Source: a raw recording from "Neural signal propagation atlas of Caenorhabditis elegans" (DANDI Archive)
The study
The authors stimulate single head neurons of immobilized, awake C. elegans one at a time, usually about every 30 s, while imaging calcium across the head, to map how activity passes between neurons and compare this with the anatomical wiring.

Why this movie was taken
It is an excerpt of one of many such recordings (113 wild-type-background animals), not chosen for its content; it may be uneventful. Worm 18 is an L4 larva, strain AML462, with nuclear GCaMP6s (brighter = more calcium) and the light-activated actuator GUR-3/PRDX-2 throughout its neurons. Small spots are neuronal nuclei; much larger blobs are probably not neurons. Left: fluorescence. Right: dF/F against the first 7 s, orange up, blue down, saturating at ±98%, each frame averaged with the one before. Two-photon pulses: RMER, 7.7–8.2 s (ring 64% from left, 61% from top of each panel); an unidentified neuron, 38.5–39.0 s (44%, 54%). The ring marks the aim from 3 s before a pulse, red during it. Spinning-disk maximum projections of about 25 planes, 2 volumes/s, 0–58.99 s; depth is lost. No motion or bleaching correction: movement gives paired orange and blue edges, and a flash only during a pulse may be laser artefact. Scale not recorded; view may be rotated or mirrored.

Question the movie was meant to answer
Does calcium change in the targeted neuron or in others after each pulse, where, when and in which direction?

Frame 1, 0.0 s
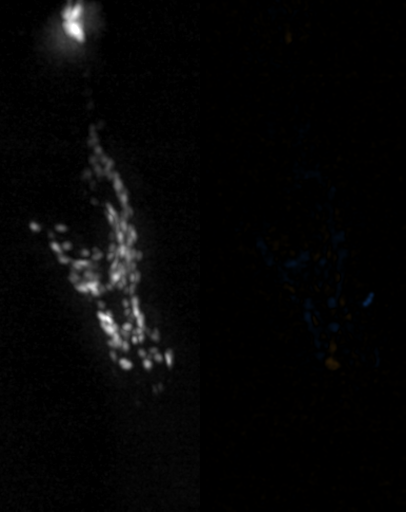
The head nervous system of an L4 worm is close to rest in the seconds before this excerpt's first pulse. Its neuronal nuclei crowd into ganglia around the nerve ring, the neuropil where most head neurons exchange chemical and electrical signals. The nucleus-poor gap between two dense groups is probably the ring. The single file thinning away from them may be the retrovesicular ganglion and ventral cord, which would put the nose toward the sparser cluster at the other end. The very bright, isolated body beyond the cord is too large to be a neuronal nucleus.

Most C. elegans neurons signal by graded depolarization. Calcium enters through voltage-gated channels and reaches the nucleus, where GCaMP6s reports it with a smoothed delay. The first pulse will activate GUR-3/PRDX-2 in RMER, one of four GABAergic RME neurons that innervate head muscle. In ablation work the dorsal and ventral RMEs limited head bending, whereas removing the left and right pair had no obvious effect [PMC4854516]. RMER's partners could then rise, fall or stay unchanged.

Calcium is near baseline in almost all nuclei. One nucleus at the presumed anterior end is slightly high, and a small elongated patch beside the ganglia is low. Because the baseline averages the first 7 s, that patch may simply brighten shortly. These differences are probably spontaneous activity or slight movement; the excerpt starts about 4 min into the recording, so traces of earlier pulses are also possible.

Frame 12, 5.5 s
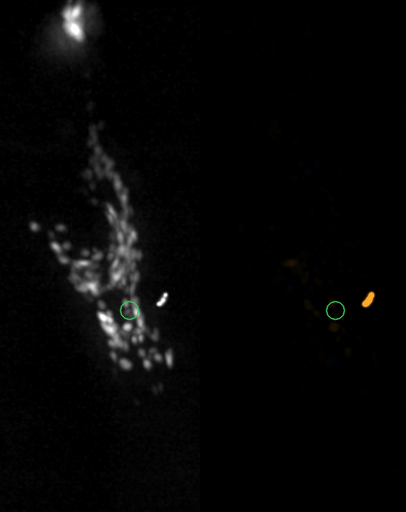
The network is still at rest, and RMER, now targeted but not yet stimulated, sits at baseline. The slightly raised nucleus at the presumed anterior end settled to baseline within about 2 s, so it was probably falling from a small spontaneous rise, or moving slightly. At 5.5 s a nucleus-sized patch across the presumed nerve ring from RMER and a nucleus just beyond RMER are faintly up. Both regions dipped by a similar amount at 1 s, so this is within spontaneous fluctuation.

The one large change is probably not neuronal. A beaded streak appears beside the ganglia at 5.5 s, in a single volume, where no resting nucleus was visible. GCaMP6s nuclei usually keep some baseline fluorescence and a rounded shape, so a fluorescent particle moving during the volume scan is more likely. It confirms that the earlier low patch came from the baseline average. No pulse falls in this excerpt so far, so nothing here can be a response to RMER's coming pulse.

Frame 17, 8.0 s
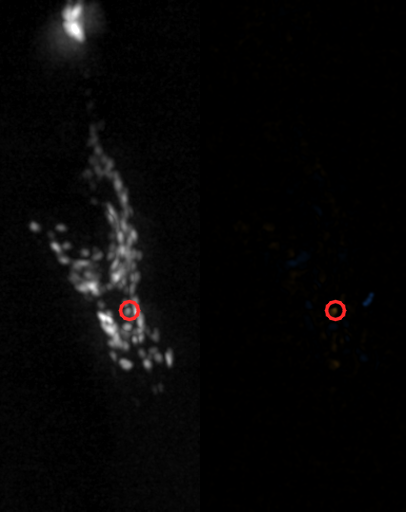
RMER is being stimulated, and its nucleus shows a first, modest rise inside the ring. It was flat at 7.5 s, before the pulse, and this frame is averaged with that one, so the true rise may be about twice as large. Light on GUR-3/PRDX-2 is thought to generate a depolarizing current that opens voltage-gated calcium channels. The timing fits an early response, but the laser is still on, so artefact cannot be excluded. A rise that outlasts the pulse would point to calcium.

No other neuron has clearly responded. The nucleus-sized patch across the presumed nerve ring went from slightly up to slightly down, and a nucleus near the presumed nose rose faintly; both changes were present by 7.5 s, so RMER did not cause them.

The streak beside the ganglia was gone by 6.0 s, leaving no nucleus behind. GCaMP6s decays over seconds, so this abrupt loss strengthens the moving-particle reading.

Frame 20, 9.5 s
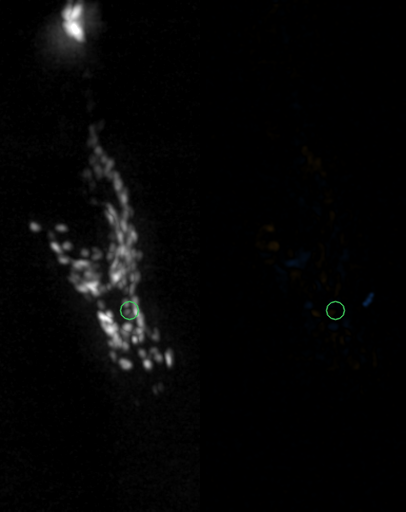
RMER shows no clear sustained calcium response, so the rise noted at 8.0 s now looks more like laser artefact than an early response. Its signal was similar at 8.0 and 8.5 s, then fell almost to baseline by 9.0 s. Because each frame includes the one before, this pattern fits a flash confined to the pulse volume. Nuclear GCaMP6s would be expected to decay over seconds, although a small residual rise remains possible. Too little GUR-3/PRDX-2 current, or depolarization that barely reached nuclear calcium, could explain the weak result.

Two neighbouring nuclei behind the presumed nerve ring, in the sparse branch away from the cord, brighten slightly from 8.5 to 9.5 s. They were already faintly up at 8.0 s and dipped before rising, so spontaneous activity or slight movement is as likely as a signal passed from RMER. The faint rise near the presumed nose has faded, and no nucleus shows a clear new inhibition.

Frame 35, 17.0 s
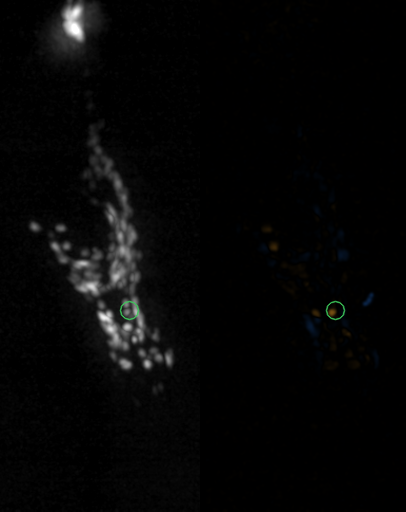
The nucleus inside the ring, probably RMER, now carries a sustained calcium rise. In single volumes it lifts clearly from about 12.0 s, roughly 4 s after the laser went off, and by 17.0 s it is about 90% brighter than at rest, with no laser on and no strong paired edge. The pulse-time flash was probably laser light, but RMER itself probably responded slowly. A modest GUR-3/PRDX-2 current that builds until calcium channels open could explain the delay. In another worm of this dataset, VB2 and OLQV also flash during the pulse, return to rest and climb seconds later. Spontaneous activity is a real alternative, because RME neurons take part in slow, brain-wide motor-related activity [PMC13661047].

A second nucleus, at a similar level on the opposite side of the head, is also up. It flickers strongly from volume to volume and was highest at 10.0 s, before RMER's main rise, so it may not follow RMER. RME neurons form gap junctions with each other [PMC5083064], making a partner such as RMEL conceivable, but its identity is unknown.

The two nuclei in the sparse branch flare at 13.0 s beside matching decreases, nearly fade by 16.0 s, then reappear. That fits tissue movement better than a signal from RMER.

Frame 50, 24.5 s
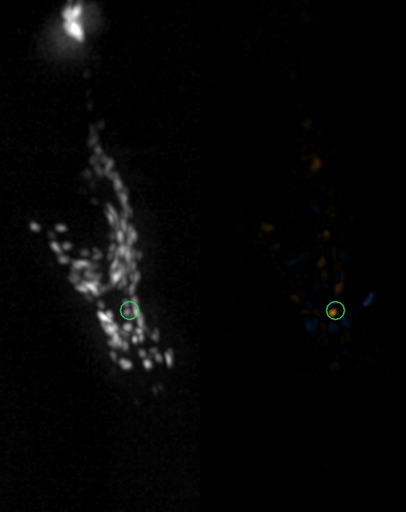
RMER, or the nucleus the ring contains, is holding a prolonged calcium rise. It strengthens further to about 22 s, then eases slightly by 24.5 s but stays well above baseline, some 16 s after the pulse. The nucleus is also brighter in the raw fluorescence and has no matching decrease beside it, so calcium explains this better than movement. Slow GCaMP6s decay alone cannot produce a signal that keeps climbing, so calcium entry probably continued. Lingering GUR-3/PRDX-2 activity, a sustained depolarization or ongoing input from other neurons could drive it, though one trial cannot exclude spontaneous activity.

The opposite nucleus has faded nearly to baseline, which gives little support to a sustained, strongly coupled response with RMER. Brief rises behind the nerve ring at 19.5 and 23.0 s do not last, and those at 23.0 s have paired edges typical of movement. A nucleus near the presumed ventral cord is up at 24.5 s, but it flickered at 22–23 s, so a link to RMER is unproven. No clear inhibition appears.

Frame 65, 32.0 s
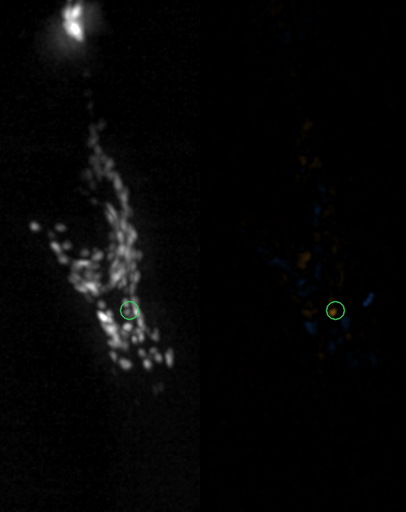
RMER, or the nucleus in the ring, is slowly coming down from its long calcium rise but is still above baseline at 32.0 s, about 24 s after the pulse. It stays strong at 26.0 and 27.0 s, then weakens over several seconds without dropping out. A gradual decline suggests that calcium entry is waning while pumps and buffers clear the ion, with GCaMP6s smoothing the fall. Fading GUR-3/PRDX-2 current or weaker input could both explain it.

The nucleus near the presumed ventral cord peaks around 26.0 s and has largely faded by 31.0 s. Several nuclei along the same strand, and RMER itself, also look brighter at 26.0 s, so a brief tissue or focus shift may contribute, and a signal from RMER remains unproven. A patch behind the nerve ring is up at 32.0 s, but it is new and lies beside decreases. A low patch across from RMER comes and goes, so it is not clear inhibition. RMER will not be fully at rest if this decline continues slowly into the next pulse.

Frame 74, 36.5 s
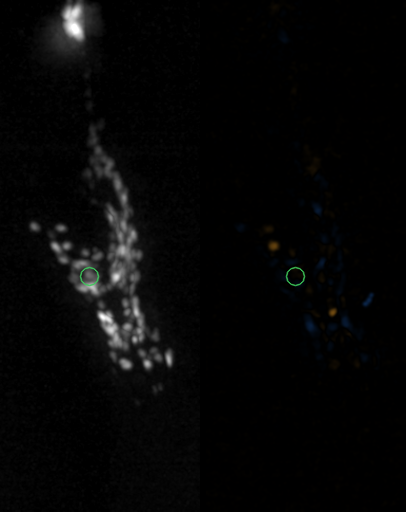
RMER, or the nucleus previously ringed, has not returned to rest. Its long decline levels off at about 34–35.5 s, then a small upturn appears at 36.0 s with no laser on and is already easing by 36.5 s. Brief renewed calcium entry from network input or spontaneous depolarization is possible, but a small focus shift could produce so short a bump. An upturn this late is hard to attribute to the first pulse. A separate nucleus touching RMER on its nerve-ring side, also inside the old ring, brightens briefly at 34.5–35.5 s, so signals here must not all be credited to RMER.

The ganglion behind the presumed nerve ring probably shifts briefly at 33.5–34.0 s, when paired increases and decreases cover several nuclei and then mostly resolve by 35.0 s. One nucleus in the sparse branch then brightens at 36.0 s and more at 36.5 s. It is compact and lacks an equally strong decrease beside it, so spontaneous calcium entry is plausible, though this branch has shown movement before.

The next target, an unidentified neuron in that ganglion, sits near baseline. The sparse-branch rise precedes its pulse, so that pulse cannot have caused it.

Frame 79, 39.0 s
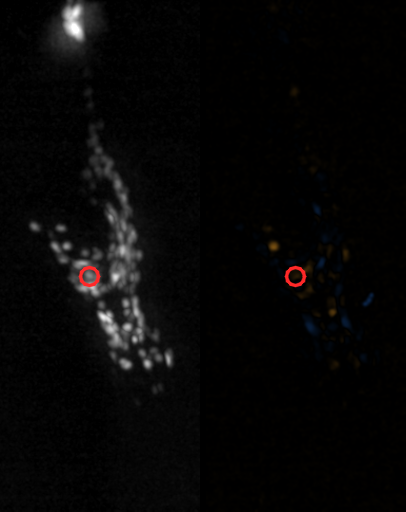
The second target is being stimulated, but its calcium response is not yet established. Its nucleus is near baseline at 38.5 s and only faintly up at 39.0 s, with the laser still on. Averaging with the previous frame would dilute a sudden rise, and the faint lift across the background suggests that pulse light may contribute. GUR-3/PRDX-2 may be starting to depolarize the cell, but only a rise that outlasts the pulse would support that.

Patches bordering the target on its nerve-ring side are also up, but they appeared by 38.0 s, so this pulse did not start them. Slight tissue movement or spontaneous activity could explain them.

The sparse-branch nucleus stays up throughout, strongest around 38.0 s. Its persistence supports spontaneous calcium entry over a brief shift. RMER, or the nucleus ringed earlier, weakens slightly again but remains above baseline, so its recovery at 36.5 s was modest. No clear new inhibition appears.

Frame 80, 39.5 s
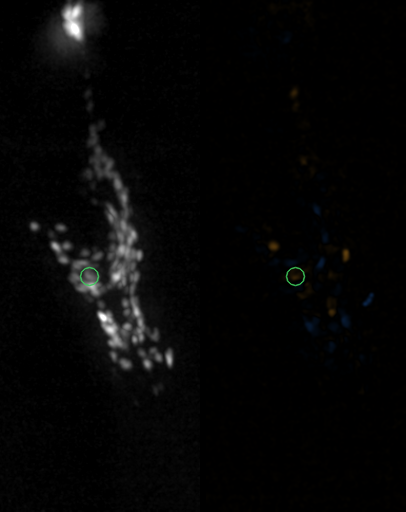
The second target has not yet responded. The faint signal still on its nucleus at 39.5 s is carried over from the pulse-time volume: the nucleus was about 40% brighter at 39.0 s, with the laser on, but is back at its resting level in the first laser-free volume. That is what stray laser light would do, and RMER's early flash looked the same. If GUR-3/PRDX-2 has begun to depolarize the cell, the calcium has not reached the nucleus in a detectable amount.

A nucleus across the ganglia, on the strand leading to the presumed cord, brightens in both raw fluorescence and dF/F. It had been creeping up from about 34 s, before the pulse, and the target itself is still quiet, so this is probably spontaneous rather than a transmitted signal. Two nuclei far along the presumed cord also rise together; at least one was already climbing before the pulse.

The sparse-branch nucleus is fading from its earlier spontaneous rise. RMER, or the nucleus ringed first, stays modestly raised. No clear new inhibition appears.

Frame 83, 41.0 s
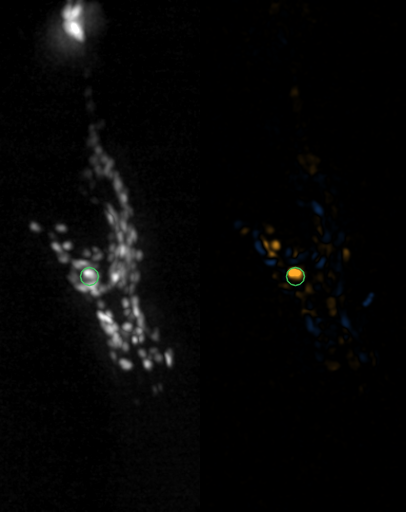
The second target has now responded: calcium in its nucleus starts upward about 1 s after the laser went off and climbs steeply over the next second. The nucleus is about 50% brighter than at rest in the 40.0 s volume, has roughly doubled by 40.5 s and has tripled by 41.0 s, when dF/F nears saturation. Laser light cannot explain a rise that starts from rest and accelerates after the pulse. GUR-3/PRDX-2 current probably depolarized the cell until voltage-gated channels opened, with nuclear GCaMP6s adding some delay. The response is much faster than RMER's, perhaps because this cell is more excitable or was better targeted.

The rise sits off-centre in the ring, and paired edges appear along the sparse branch at 40.5–41.0 s, so a slight tissue shift may contribute. No matching decrease beside the target is large enough for movement alone. That shift also makes the sparse-branch nucleus's renewed brightness hard to read as transmission. The nucleus across the ganglia stays up at 40.0 s, then dips as the target climbs; because it was rising before the pulse, it says little about relay. RMER eases slightly.

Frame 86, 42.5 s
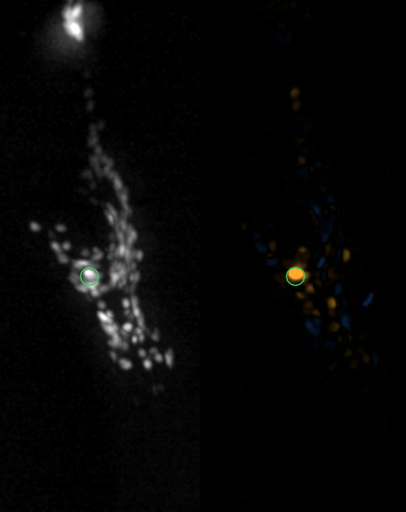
The second target is holding its calcium rise about 3.5 s after the laser went off, confirming a sustained response rather than pulse light. The saturated region spreads across more of the nucleus from 41.0 to 42.5 s, and raw fluorescence still edges up, so calcium is probably still climbing. Calcium channels likely remain open, with GCaMP6s prolonging the signal.

A small nucleus behind the target becomes faintly raised by 42.0 s and clearer at 42.5 s. It is a candidate follower, but a diffuse glow now surrounds the target, so light spilling from that bright nucleus could contribute. Nuclei on the nerve-ring side strengthen slightly, including the neighbour that touches RMER on its nerve-ring side; RMER itself does not. Some of these nuclei were up before this pulse, leaving relay, spontaneous activity and a small focus shift all possible.

The sparse-branch nucleus fades as its paired edges resolve, which supports movement as part of its 41.0 s brightness. Low patches elsewhere were already present, so no new inhibition is clear.

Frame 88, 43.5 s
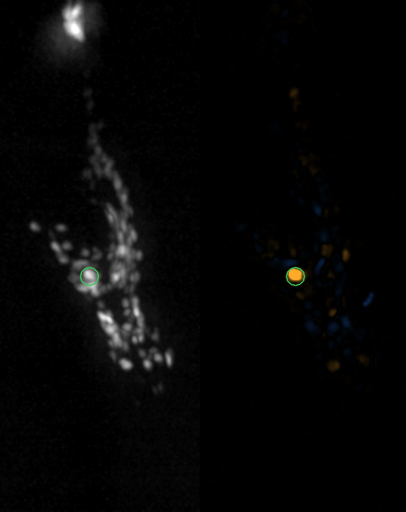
The second target keeps its large calcium rise about 4.5 s after the laser went off. Its dF/F is still saturated at 43.5 s, although raw fluorescence looks slightly dimmer than at 42.5 s. Calcium may therefore have stopped climbing, though a shift in focus could look the same, and the saturated display cannot settle it.

The candidate follower behind the target has not held up. It fades by 43.5 s along with the glow around it, and a low strip appears between it and the target. Nuclei on the nerve-ring side, including one beside RMER, lose much of their raw brightness within 0.5–1 s. Nuclear GCaMP6s usually decays more slowly, so a small tissue or focus shift probably explains part of these changes, and the low strip is not good evidence of inhibition.

RMER, or the nucleus first ringed, is only weakly raised. One nucleus near the presumed nose strengthens from 43.0 to 43.5 s, but with the tissue moving, it is not yet a convincing follower.

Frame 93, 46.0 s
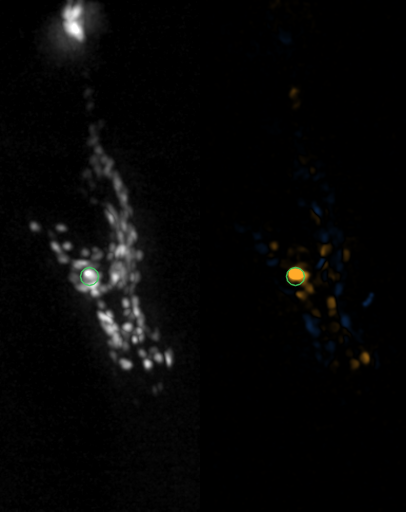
The second target is still holding its strong calcium rise, about 7 s after the laser went off. Its dF/F stays saturated throughout, and at 46.0 s its raw fluorescence is the brightest so far. The dimming at 43.5 s was therefore probably a focus change rather than the start of recovery. Calcium entry must have continued or be clearing slowly.

The nuclei on the target's nerve-ring side, including RMER's neighbour, rise at 44.0–44.5 s, weaken at 45.0 s and strengthen again by 46.0 s. The low strip behind the target does the reverse. These changes are shared and quickly reversed, which fits small tissue movements better than transmission or inhibition, although some calcium may lie beneath them.

Two other nuclei behave differently, with steadier rises. Near the presumed nose, the nucleus noted at 43.5 s fades while an outer neighbour, which sat at or below baseline through the pulse, starts up at about 42 s and is some 60% above baseline by 44–46 s. On the strand leading to the presumed cord, a nucleus nearer the target than the one already active was flat until about 42 s and has climbed about 80% by 46.0 s. Both are candidate followers, about 3–4 s behind the laser. Synaptic or extrasynaptic relay could produce such a delay, but so could spontaneous activity in one trial.

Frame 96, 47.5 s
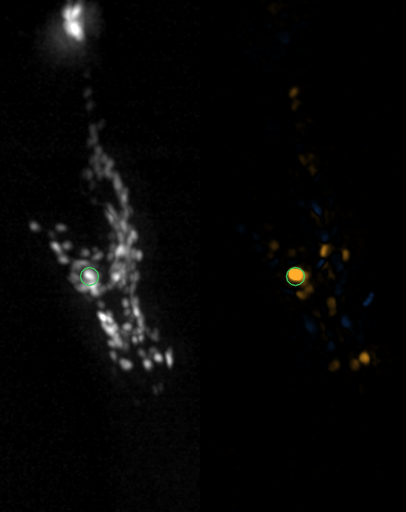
The second target is still in a prolonged calcium-high state, about 8.5 s after its pulse. Its dF/F remains saturated, but its raw fluorescence and surrounding glow shrink slightly from their maximum near 46 s, which hints that the peak may be past.

The inner nucleus on the strand leading to the presumed cord, nearer the target, strengthens to nearly twice its resting brightness by 47.0 s. It is not the outer nucleus that was active around the pulse: this one was quiet until about 42 s. A decrease lies beside it, but that decrease was present before the pulse and did not deepen as the nucleus rose, so movement explains the rise poorly. Delayed synaptic or extrasynaptic input from the target is plausible, though spontaneous activity is not excluded.

Near the presumed nose, two nuclei rise alongside the outer one from about 46 s. Joint sensory-neuron activity is conceivable, although their simultaneous onset also fits a small focus shift, as does the faint rise of nuclei along the cord. The two patches on the target's nerve-ring side fade a little. Some anterior nuclei alternate in raw brightness from volume to volume, probably through scanning, so brief raw changes are weak evidence of calcium. No new inhibition is clear.

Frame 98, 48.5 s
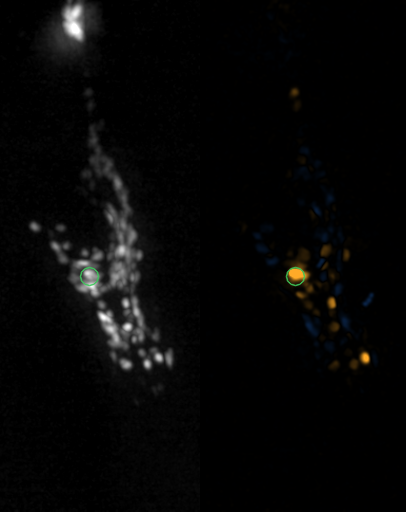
The second target still holds high calcium about 9.5 s after its pulse, but a small tissue or focus shift now overlies the network activity. Its dF/F remains saturated over a flatter area, while its raw fluorescence has dropped by about a fifth from its 46 s maximum, as glow spreads to one side. Movement probably explains much of this quick dimming, although the start of slow calcium clearance could lie within it.

Several sparse-branch and cord nuclei dip together between 48.0 and 48.5 s. Such widespread, abrupt dimming is poor evidence of inhibition.

The neighbour touching RMER on its nerve-ring side strengthens to about twice its resting brightness, while RMER itself keeps fading toward rest. The neighbour had begun to brighten before the pulse and swings with the focus, so relay from the target is unproven. The outer nucleus near the presumed nose also climbs while its two neighbours stay weak, so the possible joint sensory activity noted at 47.5 s looks less likely. Spontaneous or delayed input could drive this cell, with movement adding to its rise. The inner strand nucleus loses almost half its rise within about 1 s, too fast for nuclear GCaMP6s, so the shift probably dims it too.

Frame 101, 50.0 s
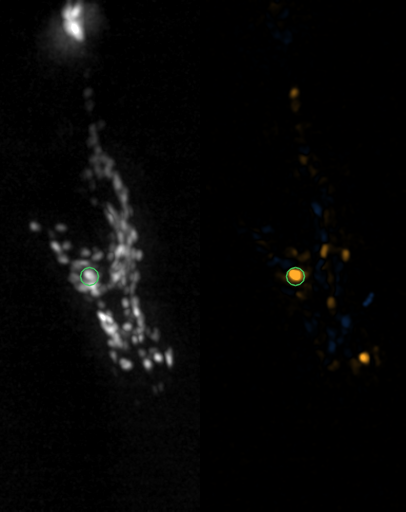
The second target still holds high calcium about 11 s after its pulse, while the tissue around it appears to settle from the shift at 48.5 s. Its dF/F stays saturated, becoming rounder and more central in the ring as the glow beside it fades. Its raw fluorescence recovers only partly and stays below its 46 s maximum, so slow calcium clearance has probably begun behind the saturated display.

Many of the dips in the sparse branch and cord weaken or reverse by 50.0 s, supporting movement rather than inhibition.

RMER's neighbour and the patches on the target's nerve-ring side weaken together. The neighbour's climb at 48.5 s therefore probably owed much to focus.

Two signals survive the settling. The outer nucleus near the presumed nose stays strongly up, at more than twice its resting brightness, and the inner nucleus on the strand toward the presumed cord rebounds to its highest level yet, about double its resting brightness. Both were quiet through the pulse and began to rise 3–4 s after it, so they are the best candidates for a slow relay from the target. One trial cannot separate that from spontaneous activity. The outer strand nucleus, active since before the pulse, is only moderately raised.

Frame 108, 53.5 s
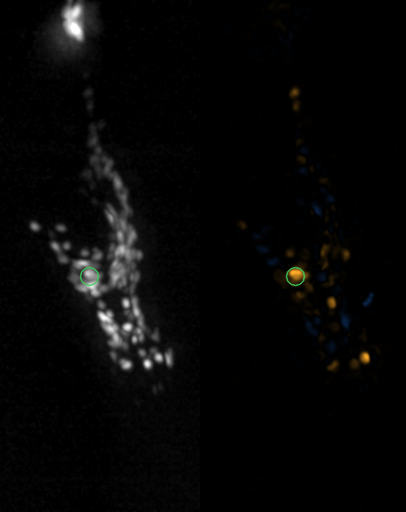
The second target is recovering. Its dF/F stays saturated through 52.5 s, but raw fluorescence has been drifting down since about 47–48 s, and by 53.0–53.5 s the nuclear rise is about half its maximum, some 14 s after the laser went off. From 53.0 s the half of the nucleus away from the presumed cord drops below the display ceiling, and more of it follows. As GUR-3/PRDX-2 current wanes, calcium channels would close and pumps and buffers would clear the ion. The loss is uneven, and sparse-branch nuclei again show increases beside decreases at 53.5 s, so a focus shift probably exaggerates this step.

The inner strand nucleus across the ganglia weakens over the same seconds, from about 100% to 50% above baseline. Falling with the target, having risen after it, is what a relayed signal would do, but the shared focus change weakens that argument. RMER's neighbour brightens mainly at 53.5 s, when movement is suspect. A nucleus just behind the target has crept up smoothly since about 45 s and is now about 50% above baseline. Near the presumed nose, the outer nucleus remains strongly raised, and its neighbours regain a weak signal from 50.5 s, so their fading at 50.0 s was temporary. No new inhibition is clear.

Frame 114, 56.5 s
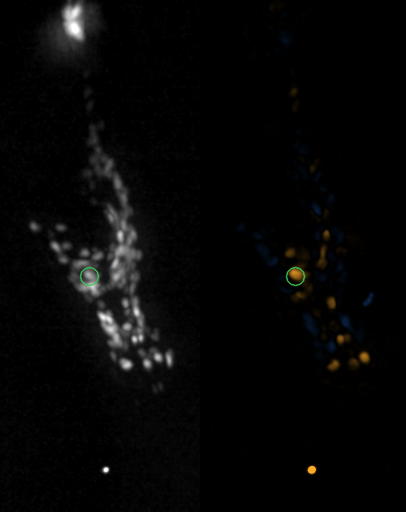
The second target is now recovering more convincingly. Its calcium signal rebounds slightly at 54.0–54.5 s, so the previous step was indeed partly a focus effect, then falls from 55.0 s until the whole nucleus is below the display ceiling at 56.5 s, about 17.5 s after the laser went off. Raw fluorescence is lower too, with the rise down to about 40% of its maximum. Calcium clearance probably now outpaces entry as the depolarization wanes.

A small nucleus just behind the target strengthens while the target fades, so spilled light is unlikely. It was quiet at the pulse and has climbed almost continuously since about 45 s, which suits a late follower or a slow spontaneous rise better than movement. Two small nuclei in the anterior ganglion rise from about 54–55 s and are clear by 56.0 s, and a nucleus further back on the strand toward the presumed cord has climbed smoothly from about 50 s. All are visible in raw fluorescence, but such late onsets are weak evidence of relay. The outer nucleus near the nose eases but stays raised. RMER's neighbour fluctuates, while RMER itself is close to rest.

The intense spot at 56.5 s lies outside the nervous system, so it is probably a particle or artefact. No new inhibition is clear.

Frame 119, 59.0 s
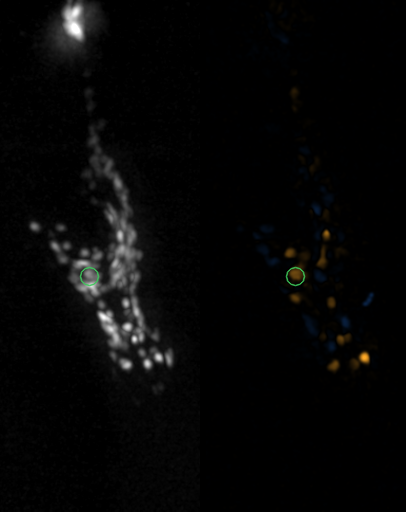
The second target keeps recovering: its nuclear calcium signal falls over this interval and at 59.0 s, about 20 s after the laser went off, roughly a quarter of the peak rise is left. The whole nucleus dims without shifting much, which fits calcium clearance as GUR-3/PRDX-2 depolarization wanes better than movement. RMER is back close to rest; the signal beside it belongs to its neighbour on the nerve-ring side, which stays modestly raised.

The small nucleus behind the target peaks near 57 s and then roughly holds while the target fades, so its signal is its own. It remains a candidate follower after one trial. The nucleus further back on the strand toward the presumed cord keeps climbing to about 80% above baseline. The two anterior-ganglion nuclei peak near 57.5–58.0 s and then ease, and the outer nucleus near the nose strengthens again; these late changes are hard to tie to the pulse. A low patch across the ganglia deepens at 59.0 s, but it is too brief to call inhibition.

The intense spot occupied a single volume, confirming a particle or artefact. Overall, the second target responded clearly and RMER probably did, more slowly. More nuclei became active after the second pulse than after the first, and a few were quiet until it, but one trial on a drifting background does not prove transmission.

